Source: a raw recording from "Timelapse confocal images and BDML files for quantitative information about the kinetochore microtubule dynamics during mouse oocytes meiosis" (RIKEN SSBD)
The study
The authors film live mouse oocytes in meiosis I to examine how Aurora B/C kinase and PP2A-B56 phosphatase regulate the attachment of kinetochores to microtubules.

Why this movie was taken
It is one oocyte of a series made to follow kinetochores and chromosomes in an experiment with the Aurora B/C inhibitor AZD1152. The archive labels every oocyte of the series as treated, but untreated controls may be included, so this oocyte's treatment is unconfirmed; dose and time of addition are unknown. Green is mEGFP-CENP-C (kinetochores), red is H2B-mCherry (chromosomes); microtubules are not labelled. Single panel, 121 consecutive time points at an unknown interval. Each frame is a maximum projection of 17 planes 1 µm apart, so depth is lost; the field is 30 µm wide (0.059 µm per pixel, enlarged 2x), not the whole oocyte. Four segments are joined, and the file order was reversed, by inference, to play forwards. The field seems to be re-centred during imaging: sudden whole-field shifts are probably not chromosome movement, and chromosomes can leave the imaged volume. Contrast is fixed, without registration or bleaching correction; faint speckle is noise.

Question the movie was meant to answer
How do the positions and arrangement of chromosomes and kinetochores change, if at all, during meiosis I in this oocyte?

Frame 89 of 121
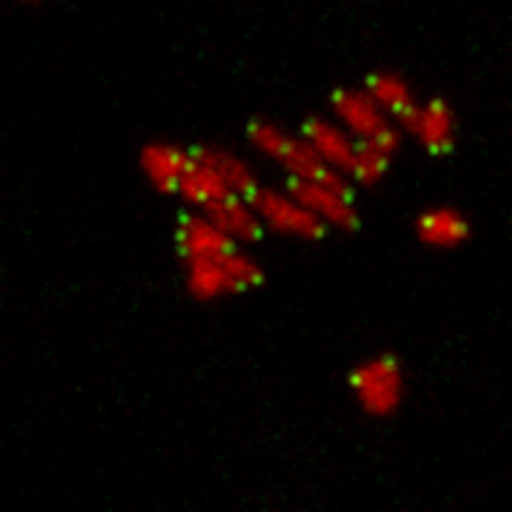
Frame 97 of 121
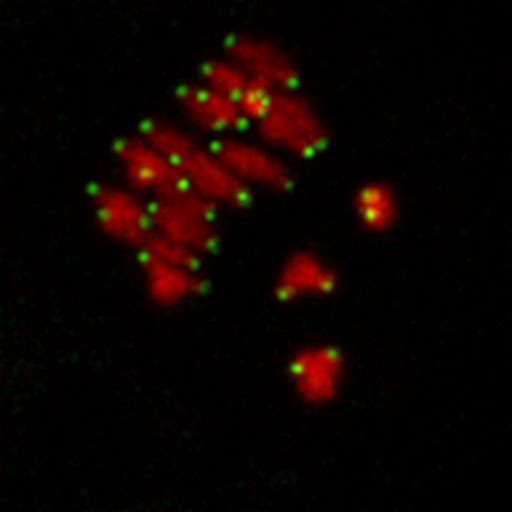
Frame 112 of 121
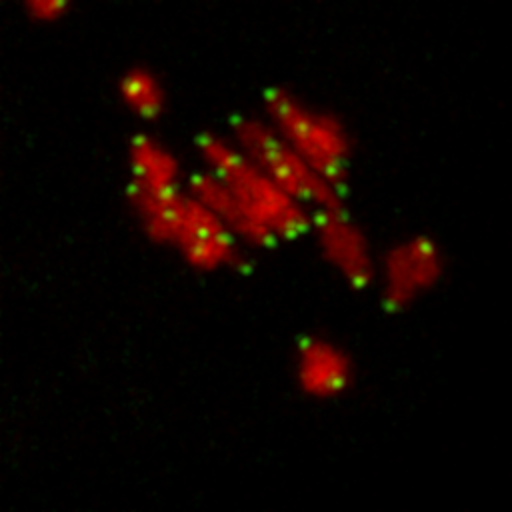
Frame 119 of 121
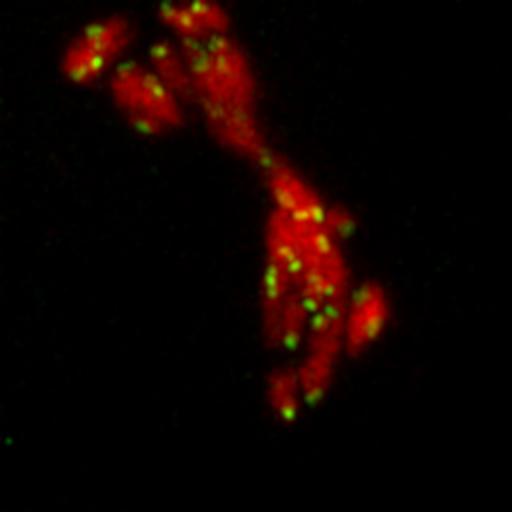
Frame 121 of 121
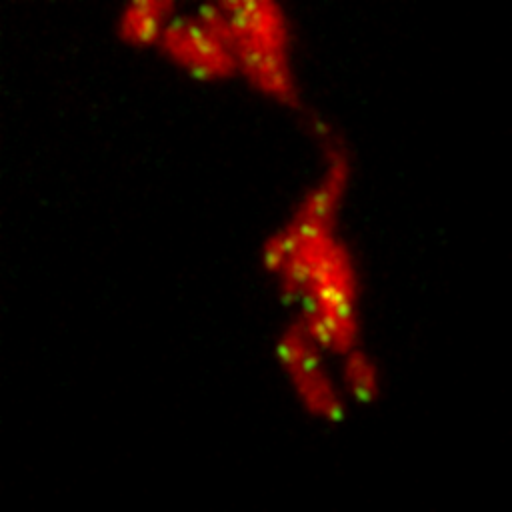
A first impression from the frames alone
Bivalents become strongly stretched across the spindle axis, away from the plate. Seen: at frame 103 a straggler has CENP-C at opposite ends, about 3.3 µm apart, and lies almost perpendicular to the plate bivalents. At frames 112-114 a straggler on the same side is again stretched, to about 4-4.3 µm, and transverse; it may be another bivalent. Known: mouse oocyte poles form from many acentriolar organising centres and can be broad or split, and stretch normally reflects opposing pulls. Inference: these homologs may be bioriented on two foci of one split pole, or on a third pole. The stretch would then be real but wrong for segregation, and tension-based stabilisation could lock it in. Rotation in depth cannot create a long projected span, though it could mislead about direction.

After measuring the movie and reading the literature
Stray chromosome pairs stretch at an angle
In one of four mouse egg cells filmed, a paired chromosome lying away from the central row was twice seen stretched at a steep angle to the pairs in the row, but what was pulling on it cannot be seen.

What cannot be tested comes first: poles and microtubules are unlabelled, depth was discarded and the treatment is unknown. The proposed split or third pole is therefore untested.

In meiosis I each chromosome pair (bivalent) should be pulled lengthwise along the spindle by its two kinetochores. The first reader saw pairs beyond the plate stretched across that direction. I find two episodes in 1 of 4 oocytes, possibly the same bivalent twice.

In the first (A), a compact straggler with kinetochores 1.6-1.8 µm apart lengthens to 3.4 µm at frame 103 and 4.4 µm at 105. Its DNA grows to aspect 2.6 with near-constant summed H2B and two kinetochores, so it is one bivalent. In frames 101-104 it lies about 60-87° from the plate bivalents; the plate's shape agrees that it is oblique (46-89°). It then turns to 26° and rejoins the plate by 106-107. That looks like congression on a tilted path, and it was not locked in. Turning out of depth may explain part of its lengthening, since it dims as it lengthens.

The second (B) moves outward over frames 111-114, from 7.5 to 13.6 µm, with a span of 3.8-4.5 µm. It is 66-76° from the mean bivalent axis but only 16-54° from the plate-shape normal, and at frame 115 only 36° from the elongating anaphase chromatin. Its stretch is therefore firmer than its transverse direction. Projection cannot lengthen a body, but with a tilted spindle axis the true angle could be near 50°. The neighbour T ends nearly parallel to the bivalent axis, so no shared third pole is needed. At frame 117 the kinetochores of B and T appear together on the lower side; later fate is untrackable.

Comparison is limited. L6 has 100 frames with a plate and all 32 of its long isolated body-frames lie within 30° of the axis. The other two have only 11 and 5 such frames; one shows a V-shaped straggler in two frames. In this movie, two of eight qualifying body-frames come before any plate exists.

The spans are ordinary: fresh oocytes average 4.87 µm. The nearest paper opened describes chromosomes oscillating between aligned and misaligned, with uncorrected attachments, after loss of Aurora C activity. What remains is the oblique elongation off the plate, which I did not find described; the probable source paper was not available. Ordinary tilted attachment explains A well and may explain B. The z-stacks or BDML tracks with a pole marker would decide.

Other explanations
1. Ordinary biorientation or congression on tilted fibres of a broad, curved spindle: A 0.7, B 0.45. For: A's angle falls 87, 50, 26° as it returns; B's modest angle to shape normal and anaphase axis.
2. Axis misjudged for B. For: bivalent axis and plate-shape normal disagree, the bivalent axis swings from 3 to 57° over 107-113, coherence only 0.12-0.50. In 115 the bivalent axis is 31° but chromatin long axis 57°. 0.4 for B; 0.1 for A.
3. End-on bivalent turning side-on, without new stretch. For: A dims as it lengthens with near-constant sum, which rotation also gives. Against: spans of 4.4-4.5 µm exceed all isolated early bodies. 0.25 as the main cause of A's growth.
4. Both kinetochores attached to one wide pole: 0.25 for B. For: outward movement, a V-shaped example in 120713_L12. Against: B is a rod with terminal kinetochores.
5. Two overlapping bivalents: <0.05 (spot count and H2B sums).
Rivals overlap and do not sum to one.

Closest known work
Nearest: PMC3937256 (opened). AURKC-mutant mouse oocytes: chromosomes oscillate between nearly aligned and misaligned, and erroneous attachments are not corrected. Same: leaving and rejoining the plate. Left as new: elongation of an off-plate bivalent at a steep angle; not described in the passages read.
PMC12457643 (opened): merotelic attachments commoner in the outer spindle. Different: equatorial periphery.
PMC5797964 (opened): chromosomes off the plate, anaphase despite them. Different: no orientation or stretch in passages read.
PMC3816256 (opened): over-stretch of bioriented bivalents without Sgol2; AZD1152 increases K-fibre density and reduces stretching in those oocytes.
PMC7363986 (opened): fresh-oocyte kinetochore distance 4.87 ± 0.99 µm, so these spans are ordinary for metaphase.
PMC6063951 (opened): bivalents rotate relative to the spindle axis, Aurora-dependent.
PMC12214816 (opened): attachment errors when bipolarisation is delayed. PMC6168266 (opened): early MTOC fragmentation. PMC4501430 (abstract only): many MTOCs merge into two poles.

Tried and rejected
Overlap of two bivalents: rejected. Repeated or saturated frames: rejected. Locking-in of A: rejected, it rejoins by 106-107. Shared third pole: not supported by T. Identity A = B: undecided; the middle straggler (H2B 186-231) fits B too, and both rejoin the plate around 106-107. Fate of B's homologs after 117: not trackable. Long-body tracks by simple linking gave fragments (8 in main, 17 in L6), so distinct bivalents are not counted. Projection: cannot make a long span, but can change the angle. With the spindle axis in the image plane true angles are at least the projected ones; if the axis tilts 30-45° they could be 50-59° for B at 113 and 48-54° at 114, and 55-65° for A at 104, assuming true length up to 6 µm.

